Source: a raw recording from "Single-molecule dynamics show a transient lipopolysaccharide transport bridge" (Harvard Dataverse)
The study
The authors film single dye-labelled subunits (LptA, B, C, D or E) of the machine that carries LPS from the inner to the outer membrane of bacteria (inferred to be live Escherichia coli), under several genetic and inhibitor conditions.

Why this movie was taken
It is one of many in an arabinose series (labels 0, 1, 5, 15, 30; concentrations unknown) inducing LptC(G153R), a mutant with disrupted binding to LptA; this is label 30. Yellow to white: labelled LptC, the inner-membrane-anchored subunit (tag and dye unknown; which LptC copy is labelled is not stated). Blue: cell bodies from one inverted phase-contrast still taken about 40 s earlier and repeated in every frame, so it cannot show change and may be offset. TIRF lights only the coverslip side of cells. 150 frames, 0.10 s apart, 0 to 15.2 s, the start of a 51 s recording; no stimulus is recorded. Spot-rich 30.7 µm crop, 0.080 µm per pixel, smoothed, fixed contrast, no bleach or drift correction. Spots can vanish by bleaching, blinking or leaving the lit zone; some may be dye on the glass. Brightness and spot counts are not comparable between movies.

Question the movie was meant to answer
How do individual LptC spots behave over time, moving or staying in place, when LptC(G153R) is induced?

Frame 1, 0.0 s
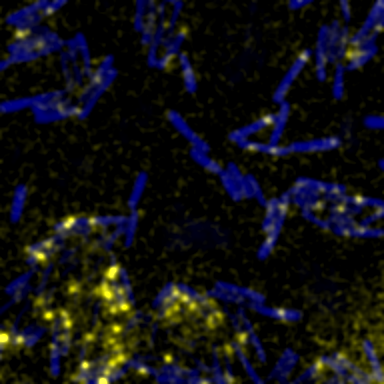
E. coli builds its outer membrane's outer leaflet from LPS made at the inner membrane, so each molecule must cross the periplasm. From other work, the LptB2FG ATPase extracts LPS from the inner membrane and pushes it onto LptC, whose single helix anchors it there while its periplasmic domain hands LPS to LptA. LptA links onward to LptD/E in the outer membrane, completing a protein bridge. A bridged LptC should be tethered to the slow-moving outer membrane and stay nearly still, while an unbridged one should diffuse in the inner membrane. G153R weakens LptC's grip on LptA, so the movie tests whether inducing it leaves LptC spots fixed or wandering. The mutant may also compete with normal LptC for LptB2FG, and the labelled copy could be either.

At the start, LptC is unevenly distributed. Many isolated rods carry no clear spot or only a few discrete ones, along the body or near a pole, while the crowded groups hold many, some bright enough to be several molecules together. Fainter haze between them could be fast-moving LptC, out-of-focus protein or background. Several spots lie off any cell outline, so dye on the glass or an offset still is possible. One frame cannot show which molecules are tethered.

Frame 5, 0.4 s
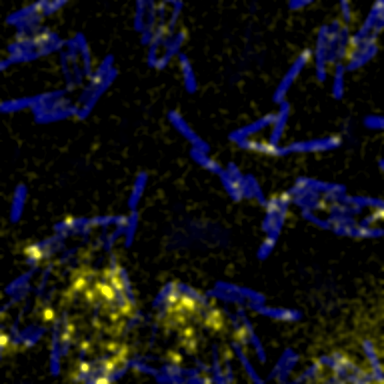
LptC now shows two behaviours: some spots hold position for the whole 0.4 s, while others shift, blur or disappear between frames. An isolated spot at the edge of the large crowded group and a bright focus inside the group barely move, as expected for LptC tethered through a bridge to the outer membrane, though dye stuck to the glass would also stay still, especially for the spot off any outline. The spot near the pole of a rod beside the second crowded group instead creeps about 0.6 µm along its cell, so that LptC is probably not tethered.

Elsewhere, two neighbouring spots at the large group's outer end go from about 1 µm apart to nearly touching within 0.2 s, and a bright spot near its apex spreads into a dimmer patch. Steps of a few tenths of a micrometre per frame fit a single-helix protein diffusing in the inner membrane, probably LptC without an LptA partner. A spot on one of the joined rods fades; bleaching, blinking or leaving the lit zone could explain it. In the densest groups, spot identities can be swapped, and 0.4 s is too short to call a tether stable.

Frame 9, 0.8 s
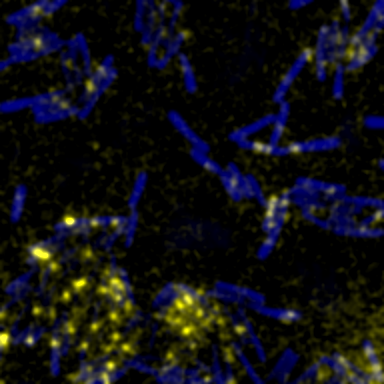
LptC's apparent holds are proving brief, with a few exceptions. The isolated spot at the edge of the large crowded group stays within about 0.2 µm until 0.7 s, then is gone at 0.8 s. The bright focus inside that group also holds, gains a close neighbour at 0.7 s, and is replaced by dimmer, scattered signal. So the earlier reading of these two as tethered LptC is weakened: release from a bridge followed by fast diffusion could explain the loss, but so could bleaching, blinking or neighbours separating.

The spot on the long rod bordering this group is a better candidate for tethering. It stays put while its brightness dips and recovers, and two fainter spots along the same rod shift only slightly from 0.6 s. Nearby, a bright pair shifts by about half a micrometre, probably unbridged LptC moving in the inner membrane. Nothing yet links either behaviour to G153R specifically.

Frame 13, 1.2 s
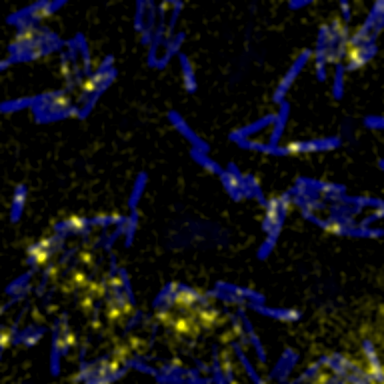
LptC on the long rod bordering the crowded group turns out to be mobile. Its bright spot holds until 0.9 s, spreads along the cell at 1.0 to 1.1 s, then appears compact again about half a micrometre away. That weakens my earlier choice of it as a tethered candidate: a tether that let go would look like this, but so would a diffusing LptC that paused, or neighbours crossing.

On the joined rods, one LptC spot stays within about 0.2 µm throughout, while its neighbour dims and is gone by 1.0 s, through movement or dye loss. The spot at a rod's pole beside the second crowded group also stays. Both lie on cell outlines and are now the better candidates for bridged LptC, though polar confinement or dye on the glass remains possible.

At the large group's outer end, the bright pair resolves: one spot barely moves after 0.9 s while its neighbours rearrange. LptC mobility therefore differs even between close neighbours, perhaps reflecting a mixture of bridged and unbridged molecules.

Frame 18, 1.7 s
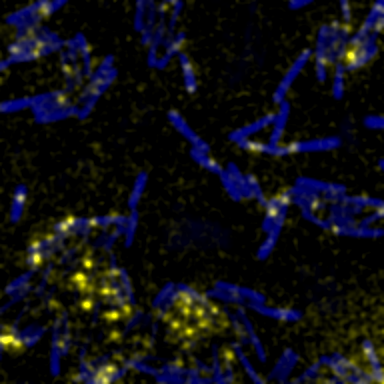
LptC still divides into brief holders and movers, and two spots inside the large crowded group now give the best evidence of slowing. Each stays within roughly 0.3 to 0.4 µm across all 0.5 s, one of them dimming at 1.4 to 1.5 s and then recovering. Bridged LptC would behave this way, but so might an unbridged one, since TonB, another inner-membrane protein, is confined to a region about 0.27 µm in radius [PMC5147803]. Cell outlines there are too faint to exclude dye on the glass. The brighter spot at the group's outer end also stays local, creeping slightly while fading.

On the long rod, LptC spreads at 1.3 s, is compact about 1 µm away by 1.4 s, holds to 1.6 s, then elongates. Such alternation could mean transient capture, or several diffusing molecules crossing.

The joined-rods candidate persists but dims, while another spot appears about 3 µm away at 1.4 s, probably a separate molecule. My polar candidate ends: its bright spot is lost between 1.5 and 1.6 s. The faint point left about 0.6 µm farther inward is probably separate dye, not the same molecule moving. G153R's contribution remains unresolved.

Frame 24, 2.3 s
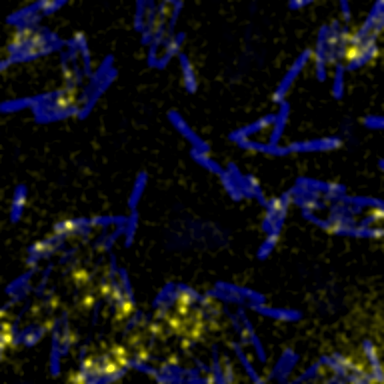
LptC's slow fraction now looks firmer. The two holders inside the large crowded group last the whole 0.6 s, one fixed within about 0.3 µm, the other creeping about 0.4 µm. A third beside them stays equally local, and a fourth, on the rod along the group's inner flank, barely moves from 1.9 s. One holder dims at 2.0 s, brightens in place at 2.1 to 2.2 s, then dims again. Return to one site suggests confinement with blinking or visiting molecules, though not necessarily a bridge to LptA. A bright focus in the far cell cluster and a spot on the isolated short rod also stay within about 0.3 to 0.4 µm; the latter's clear cell outline makes glass-bound dye less likely.

Along the bordering rod, LptC alternates again between compact and stretched signal, as expected for several molecules diffusing in the inner membrane. The joined-rods candidate is lost by 2.3 s, so its hold ended through movement or dye loss. Mobile and slow LptC coexist, but G153R's share in either is still unknown.

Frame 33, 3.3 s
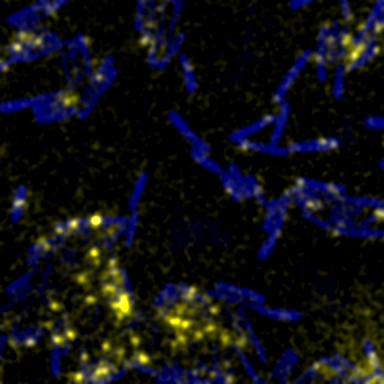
LptC's slow fraction persists over this second, with most of the earlier holders still near their sites. LptC on the rod along the crowded group's inner flank stays within about 0.4 µm, extending its hold to 1.4 s, then brightens and elongates at 3.3 s, probably because another molecule comes close. The far-cluster focus is similarly local. Such lasting confinement fits bridged LptC, although successive visitors to one site remain possible.

Of the group's interior holders, one stays within about 0.4 µm and another fades at 2.9 s before returning nearby. A third wanders about 0.8 µm and appears to come back, which is loose for a rigid tether. The short-rod candidate weakens, since its signal fades at 2.7 to 2.9 s before returning.

On the bordering rod, a second LptC spot emerges at 2.9 s, about 2.5 µm from the first, and stays put while brightening, as the original disperses and partly re-forms. Capture of diffusing LptC could explain this, as could arrival or dye recovery. G153R's role remains unresolved.

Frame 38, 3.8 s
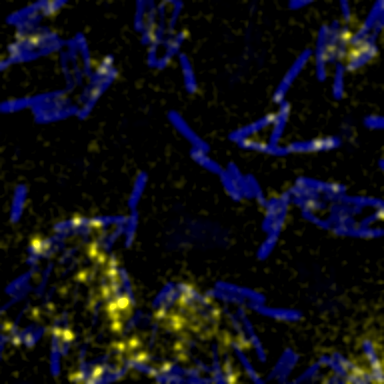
LptC's apparent captures keep ending or loosening while the crowded group's slow fraction shrinks only partly. On the bordering rod, the second LptC spot stays compact to 3.4 s, stretches along the cell at 3.5 to 3.6 s, then returns dimmer near the same site. That weakens stable capture and fits several molecules sharing a region, one perhaps moving off.

On the inner-flank rod, the bright focus persists, broadens at 3.6 s, and separates from a neighbour by 3.8 s, supporting my reading that a second LptC had come close. One interior holder stays within about 0.3 µm throughout, still the behaviour expected of bridged LptC, whereas another fades after 3.6 s and a third resolves into two spots.

The short-rod candidate fades after 3.3 s and stays dark from 3.6 s, so its confinement ended by movement or dye loss. In the second crowded group, an elongated focus disperses into weaker spots, probably as diffusing LptC rearranges. Without a comparison, G153R's contribution remains unresolved.

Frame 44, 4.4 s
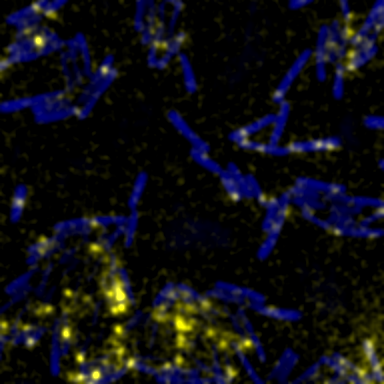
LptC on the bordering rod is confined at two sites about 1.5 µm apart until one empties. Both spots stay in place from 3.8 to 4.0 s. One is nearly gone at 4.1 s, while the other holds within about 0.2 µm to 4.4 s as it dims. The survivor does not brighten, so merging is unlikely. Bleaching, or release followed by fast diffusion, would explain so sudden a loss. The survivor partly revives the case for capture on this rod.

Just beneath the rod, another LptC spot stays local before fading at 4.4 s, and a holder deeper in the group keeps within about 0.3 µm throughout, as bridged LptC should. The inner-flank focus instead becomes several spots, its brightest point about 0.5 µm from the start, so probably a cluster of LptC rather than one tethered molecule.

The short rod regains signal by 4.2 s, so its dark spell could be blinking or a new arrival. G153R's role remains untested here.

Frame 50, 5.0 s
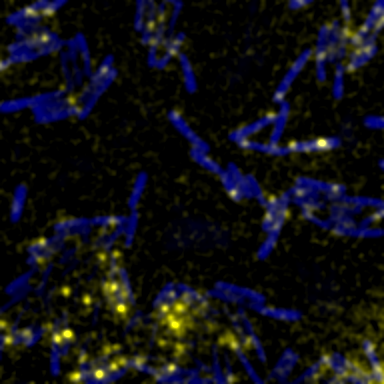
LptC now gathers from a stretched signal into one settled spot on the joined rods. At 4.4 s it shows as two dim peaks about 0.9 µm apart near the rod's pole; by 4.5 to 4.6 s they close into one compact spot between them, which stays within about 0.3 µm to 5.0 s. Capture of one diffusing molecule by LptA would sharpen its light without adding to it. Here the total light along this stretch rises by roughly 40% by 4.8 to 5.0 s, so two or more LptC molecules coming close together, or a new arrival, is more likely. The clear cell outline makes glass-bound dye less likely.

On the inner-flank rod, LptC at one end stays within about 0.3 µm for the whole interval while its neighbours rearrange and mostly dim. So this cluster probably does contain a confined molecule among mobile ones. Two interior holders persist too.

On the bordering rod the survivor fades by 4.6 s, and a spot appears at 4.7 s about 1.5 µm away and holds to 5.0 s. It lies on the far side from the site that emptied, so that site has not been refilled. The short-rod signal fades again. G153R's effect remains untested.

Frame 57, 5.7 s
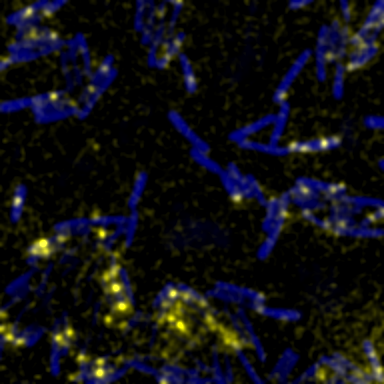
LptC's settled spot on the joined rods comes apart. It stays compact to 5.1 s, stretches along the cell by 5.2 to 5.3 s, and by 5.7 s is several weaker spots spread along the rod. The hold lasted only about half a second, and the total light around it shows no lasting fall until after 5.5 s. Several LptC molecules drawing apart therefore fits better than one molecule bleaching or a single bridge letting go, although a weakened LptA grip could still make each pause brief.

At the end of the inner-flank rod, LptC keeps its place until 5.3 s, nearly vanishes at 5.5 to 5.6 s, then is bright at the same site at 5.7 s. Blinking of a tethered molecule or reoccupation of the site fits better than wandering. One holder deep in the crowded group also remains within about 0.3 µm, whereas two isolated spots nearby fade within 0.2 s, by movement or dye loss.

The short rod regains LptC signal from 5.5 s, another return that cannot separate blinking from a new arrival. G153R's contribution remains unresolved.

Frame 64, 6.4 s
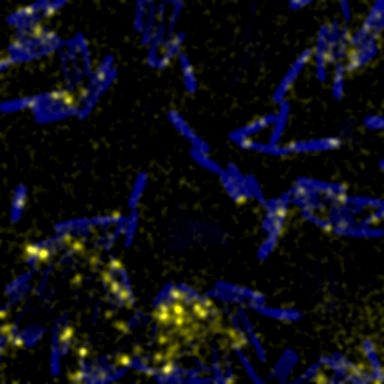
LptC's slow fraction is still present, but one of my better tethering candidates has failed. On the inner-flank rod, the bright LptC at the end keeps its place until 5.8 s, then shifts about 1 µm inward by 6.4 s as it dims, too far for a firm bridge unless one molecule went dark and another took over. That weakens my 5.7 s reading of the end as a site of lasting confinement. Its neighbour, about 1.5 µm away at first, stays within about 0.3 µm throughout while dimming, and now fits bridged LptC better. A spot at the tip of a small central cell cluster is also local, within about 0.4 µm.

On the joined rods, LptC keeps redistributing: several spots lie along the rod until 6.1 s, one focus dominates at 6.2 s, and by 6.4 s the main signal is near the far pole. Several mobile molecules pausing briefly probably explain this. At the crowded group's outer end, a blurred LptC patch resolves into a close pair that stays local from 6.1 s. G153R's share remains untested.

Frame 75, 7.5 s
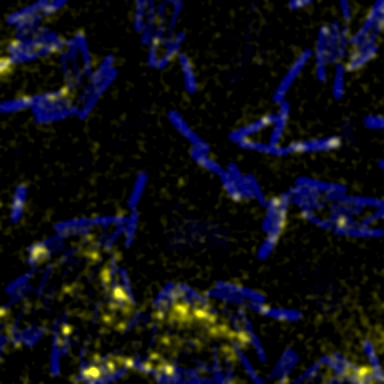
LptC's slow fraction persists, and one interior holder in the large crowded group is now among its steadiest. It stays within about 0.3 µm for the full 1.1 s, brightening at 6.6 to 6.9 s and then dimming in place, as if another LptC joined and left or lost its dye. Bridged LptC would behave this way, but glass-bound dye is not excluded. On the inner-flank rod, LptC near the end facing the second crowded group stays within about 0.4 µm, blurring at 7.1 s before sharpening, while signal farther along disperses. That supports a recurring confinement site more than a single firm tether. The small central cluster's tip spot also remains local.

On the joined rods, LptC occupies a mid-rod region, the far pole and a place near the opposite end through most of the interval. The mid-rod signal ranges over about 0.6 µm, and the brightest place changes between them. Separate molecules in several regions explain this better than one molecule shuttling. The bordering rod's spot is brief: it brightens by 6.8 s, then is gone by 7.3 s. G153R's share remains untested.

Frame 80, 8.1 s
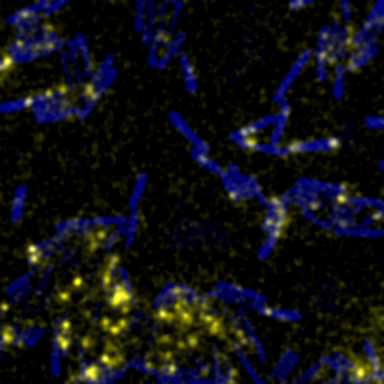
LptC's steadiest interior holder lets go. In the large crowded group it stays compact to 7.5 s, spreads along its cell at 7.7 to 7.8 s, and resolves into two spots by 7.9 s, so it was probably two or more LptC molecules that drew apart and slowed again. That smear along the cell also argues against dye on the glass.

On the joined rods, LptC holds three sites at once. The pole spot stays within about 0.3 µm throughout, while the mid-rod spot and one near the opposite end shift by no more than about 0.5 µm and brighten. Clear outlines favour cell-associated LptC, and bridging could hold it, though a pole can also confine a diffusing protein.

Deep in the crowded group, a pair about 1.3 µm apart keeps its spacing for the full 0.6 s, and a third LptC spot appears between them at 8.1 s. Another pair sharpens and stays local from 7.7 s. The inner-flank focus stretches without leaving its site. G153R's share remains untested.

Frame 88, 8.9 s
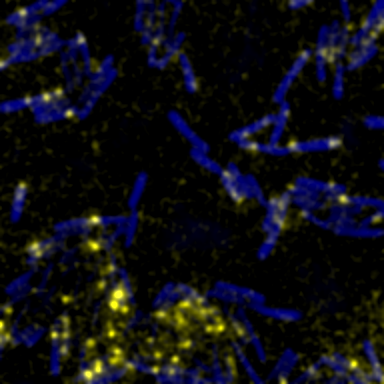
LptC's bright focus on the inner-flank rod proves to be several molecules, at least one of them confined. It stays within about 0.2 µm, compacts by 8.4 to 8.6 s, then elongates at 8.8 s and separates into two or three spots by 8.9 s, the clearest about 0.8 µm away. A bridged LptC joined briefly by mobile ones would do this.

Elsewhere the holds end. The evenly spaced pair deep in the group blurs with its newcomer at 8.2 s and leaves one main spot, so it was not lasting. Of two isolated interior spots, one is lost by 8.5 s while the other creeps about 0.3 µm. On the bordering rod, LptC holds one site from 8.2 to 8.5 s, fades at 8.6 s, and is bright about 1.4 µm away by 8.8 s, either by diffusion and recapture or as another molecule.

The joined rods' pole signal dims near 8.6 s, then recovers in place, supporting a polar confinement site. G153R's share remains untested.

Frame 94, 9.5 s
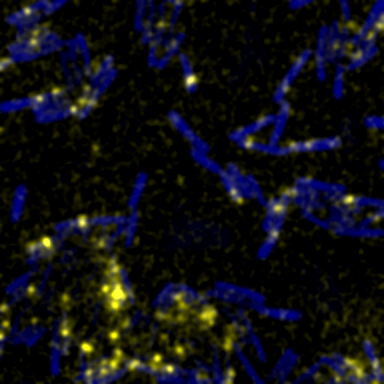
LptC on the inner-flank rod now holds two neighbouring sites, which partly corrects my 8.9 s picture of one confined molecule joined only briefly by mobile ones. The bright focus and its companion, about 0.9 µm apart, each stay within roughly 0.2 to 0.3 µm for the full 0.6 s while signal around them rearranges. Two bridged LptC molecules, or small groups of them, would do this; the overlapping cells could also hide replacements.

On the bordering rod, LptC instead repeats its pause-and-relocate pattern. Its spot stays put to 9.1 s, fades by 9.3 s, and compact signal returns about 1 µm along the cell at 9.5 s, by diffusion and recapture or as a different molecule. The joined rods' pole signal weakens, leaving several dim spots along the rod, so that three-site hold has ended.

Near the pole of a small rod below the upper cell cluster, faint LptC becomes compact and bright at 9.4 s and stays to 9.5 s, perhaps a mobile molecule slowing or a second arriving. G153R's share remains untested.

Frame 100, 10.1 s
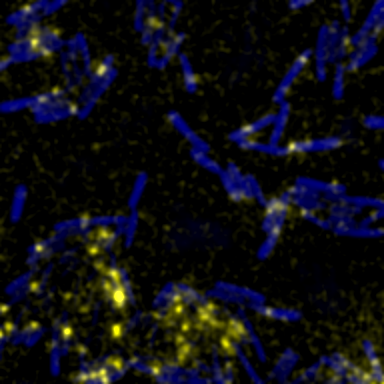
LptC on the joined rods now gives one of its cleanest holds: as the dim signal along the rod gathers, a mid-rod spot brightens from 9.6 s and stays within about 0.2 µm to 10.1 s. It returns to within about 0.2 µm of the place where LptC held for roughly 1.4 s from 0.8 s, and close to where it lingered up to 9.0 s. The clear outline favours LptC in a cell. Capture at a persistent bridge would bring LptC back to one place, as would another fixed confining structure.

On the inner-flank rod, LptC's bright focus keeps its place within about 0.3 µm, dimming at 9.7 s and then becoming compact, while its companion is no longer distinct after 9.6 s. So the two-site arrangement from 9.5 s was short-lived, with one site persisting.

The bordering rod's LptC stays put this time until 10.0 s and fades in place. An interior holder lasts equally long, then is gone at 10.1 s, through bleaching, blinking or release. The small rod's polar brightening fades by 9.6 s, only partly returning at 9.9 s, so it was not stable capture. G153R's share remains untested.

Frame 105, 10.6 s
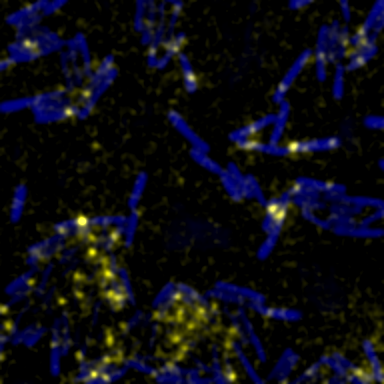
LptC's clearest hold on the joined rods now reaches about 1 s. The mid-rod spot stays within about 0.2 µm throughout, even as another spot appears near that rod's pole at 10.5 s. It is approaching the length of the first hold at this place, from 0.8 to 2.2 s, and is stiller. That fits a bridged LptC, although replacement at one site is possible.

The bordering rod's LptC returns where it had faded, gathering from 10.3 s into a compact, very bright spot by 10.6 s. Reoccupation or blinking at a persistent site would do this, and the brightness suggests more than one molecule. The small rod's polar LptC likewise recovers in place from 10.4 s, so my dismissal of that site was too strong.

Other holds end. The inner-flank focus stays put to 10.4 s, then breaks into weaker spots, and two interior holders fade by 10.4 s. Beside the small central cluster, a bright LptC focus resolves into two spots about 0.6 µm apart, so it was probably two molecules close together. G153R's share remains untested.

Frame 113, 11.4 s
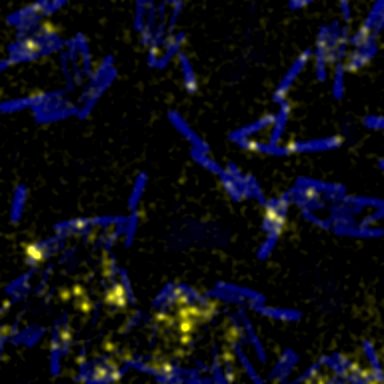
LptC on the joined rods makes its strongest case yet for tethering: the mid-rod spot stays within about 0.2 µm throughout, stretching the hold to roughly 1.8 s as it dims. It is about as still as a point of dye lying off the cells. That point, fixed until now, vanishes at 11.1 to 11.2 s without fading beforehand, as one bleaching dye would. The mid-rod spot is roughly three times brighter, so it probably holds several LptC molecules rather than one. About 3 µm along, diffuse LptC gathers from 10.9 s and is compact by 11.1 s, staying put to 11.4 s, as expected if a diffusing molecule is captured.

The bordering rod's bright LptC is lost between 10.7 and 10.9 s, leaving or replaced by a fainter spot at nearly the same site. Bleaching or departure of one of several molecules would explain that. Just beyond this rod, hazy signal at a cell end condenses into a very bright close pair by 11.3 s, so several LptC molecules probably slow there together.

Among three interior spots, one stays within about 0.3 µm from 11.0 s, one brightens and dims in place, and one creeps about 0.7 µm, too loose for a firm bridge. G153R's share remains untested.

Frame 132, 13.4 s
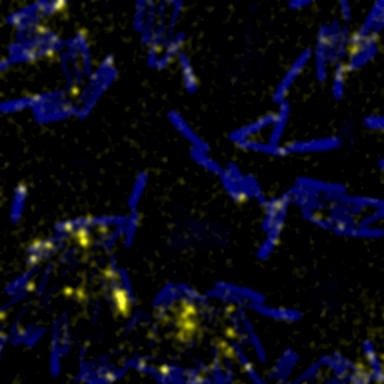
LptC's best tethering case has ended. On the joined rods, the mid-rod spot holds until about 11.6 s, making roughly 2 s in all, and fades in place by 11.8 s. Its newly gathered neighbour instead shifts about 0.7 µm toward the bend between two rods by 11.7 s, too far for a firm tether, and signal roams near that bend until about 13.0 s. So dye loss or release would explain the first ending, and movement or another molecule the second.

LptC on the inner-flank rod refills its confinement site: it is scattered at 11.7 s, compact near the rod's end by 12.0 s, and stays within about 0.2 µm to 13.1 s. A companion about 0.9 µm away from 12.4 s recreates the two-site arrangement I called short-lived, before both blend into one streak. Recurrent occupancy fits bridges, or another confining region.

Across the field, LptC signal is now about a third below its average over the first 10 s, so bleaching probably accounts for some lost spots. The very bright pair beyond the bordering rod disperses by 12.4 s. New spots at the isolated short rod's pole and on the central cell chain hold from 12.8 s. G153R's share remains untested.

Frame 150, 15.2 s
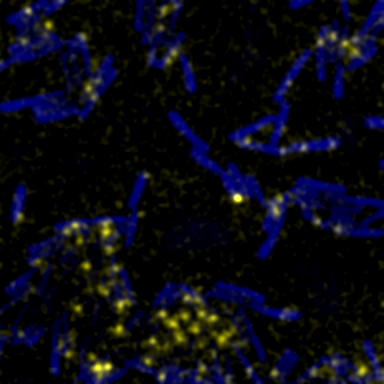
LptC on the inner-flank rod keeps returning to, or staying at, one site. Its brightest signal lies within about 0.4 µm from 13.7 s onward, swelling at 14.0 s and fading in place by 15.2 s, as expected if mobile LptC joins a confined molecule and then leaves or loses dye. The tip spot of the small central cluster nearly vanishes at 13.7 s, then brightens and holds within about 0.2 µm from 14.6 s. A pole above the bordering rod keeps LptC for about 1.2 s before dimming.

Mobile LptC persists too. The bordering rod's spot holds from 14.3 to 14.9 s, then stretches, and the joined rods regain several spots. On the short rod, LptC is at both poles, about 2 µm apart, from 14.9 to 15.1 s, one fading as the other brightens, so these are different molecules rather than one crossing the cell.

The field stays about a third dimmer than in the first 10 s, as bleaching would leave it. Overall, LptC shows brief and longer holds alongside diffusion, consistent with intermittent bridging. This movie alone cannot give G153R's share.

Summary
LptC is anchored in the inner membrane by one helix. In other work, it receives LPS from LptB2FG and passes it to LptA, which links to LptD/E in the outer membrane. A bridged LptC should be nearly still, while an unbridged one should diffuse. In a parallel case, inner-membrane TolA slows to outer-membrane-like mobility when a colicin bridges it outward [PMC5852019]. G153R weakens the grip on LptA.

LptC showed both behaviours from 0.4 s to 15.2 s. Of spots followed for at least 0.3 s, half lasted no more than about 0.6 s, a quarter reached 1 s and about 4% reached 2 s. On the joined rods, LptC held one mid-rod site from 0.8 to 2.2 s and again from 9.6 to about 11.6 s. The rod on the large group's inner flank kept LptC near its end for much of the movie, with gaps and rearrangements. The bordering rod's LptC repeatedly alternated between compact and stretched signal.

Slow and mobile LptC therefore coexisted throughout, with no clear trend between them, while total signal fell by about a third, mostly after 10 s, probably by bleaching. Intermittent bridging could produce the holds, but so could blinking, crossing molecules or other confinement.

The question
Some LptC spots stay in place, usually briefly, while others move or vanish. The mid-rod hold at 9.6 to 11.6 s best shows staying: it is as still as an off-cell dye point, though about three times brighter, so probably several molecules. The interior holder that smeared along its cell at 7.7 s best shows a hold ending.

Few LptC spots are that still. Among on-cell spots followed for at least 1 s, those scattering by less than 0.1 µm over their first second were 6% here and 10% in two other movies at label 30, 22% in one at label 1, and 36 to 39% in two uninduced movies. The contrast between label 30 and no arabinose remains for well-separated spots, so induction goes with fewer tightly held LptC, as expected if G153R prevents bridging. One to three crops per dose, with different spot densities, make this suggestive rather than proven, and the labelled copy is unknown.

Staying within 0.3 to 0.4 µm is weak evidence of bridging, because TonB, also an inner-membrane protein, is confined to about 0.27 µm in radius [PMC5147803]. Jumps of 1 µm in 0.1 s (1.3 to 1.4 s) more likely join different molecules.

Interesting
First, LptC returns to particular sites: the joined rods' mid-rod site, to within about 0.2 µm, the tip of the small central cluster, and the inner-flank rod's end. These may be bridge sites, confining regions or blinking dyes. I am fairly sure of the recurrence, but not of its cause. Sparse labelling with LptD imaged in a second channel would test it, with fixed cells as a blinking control.

Second, LptC is abundant in the crowded groups, yet the chain of rods near the field's centre has little. Uneven expression or dye uptake could explain this. I am fairly sure of the difference, though TIRF contact may contribute. A co-expressed reporter and a total-label image would help.

Third, many LptC-rich areas have faint phase outlines. Those cells could be damaged and more permeable to dye, or simply poorly focused. I am unsure; a viability stain and a phase focus series would separate these.

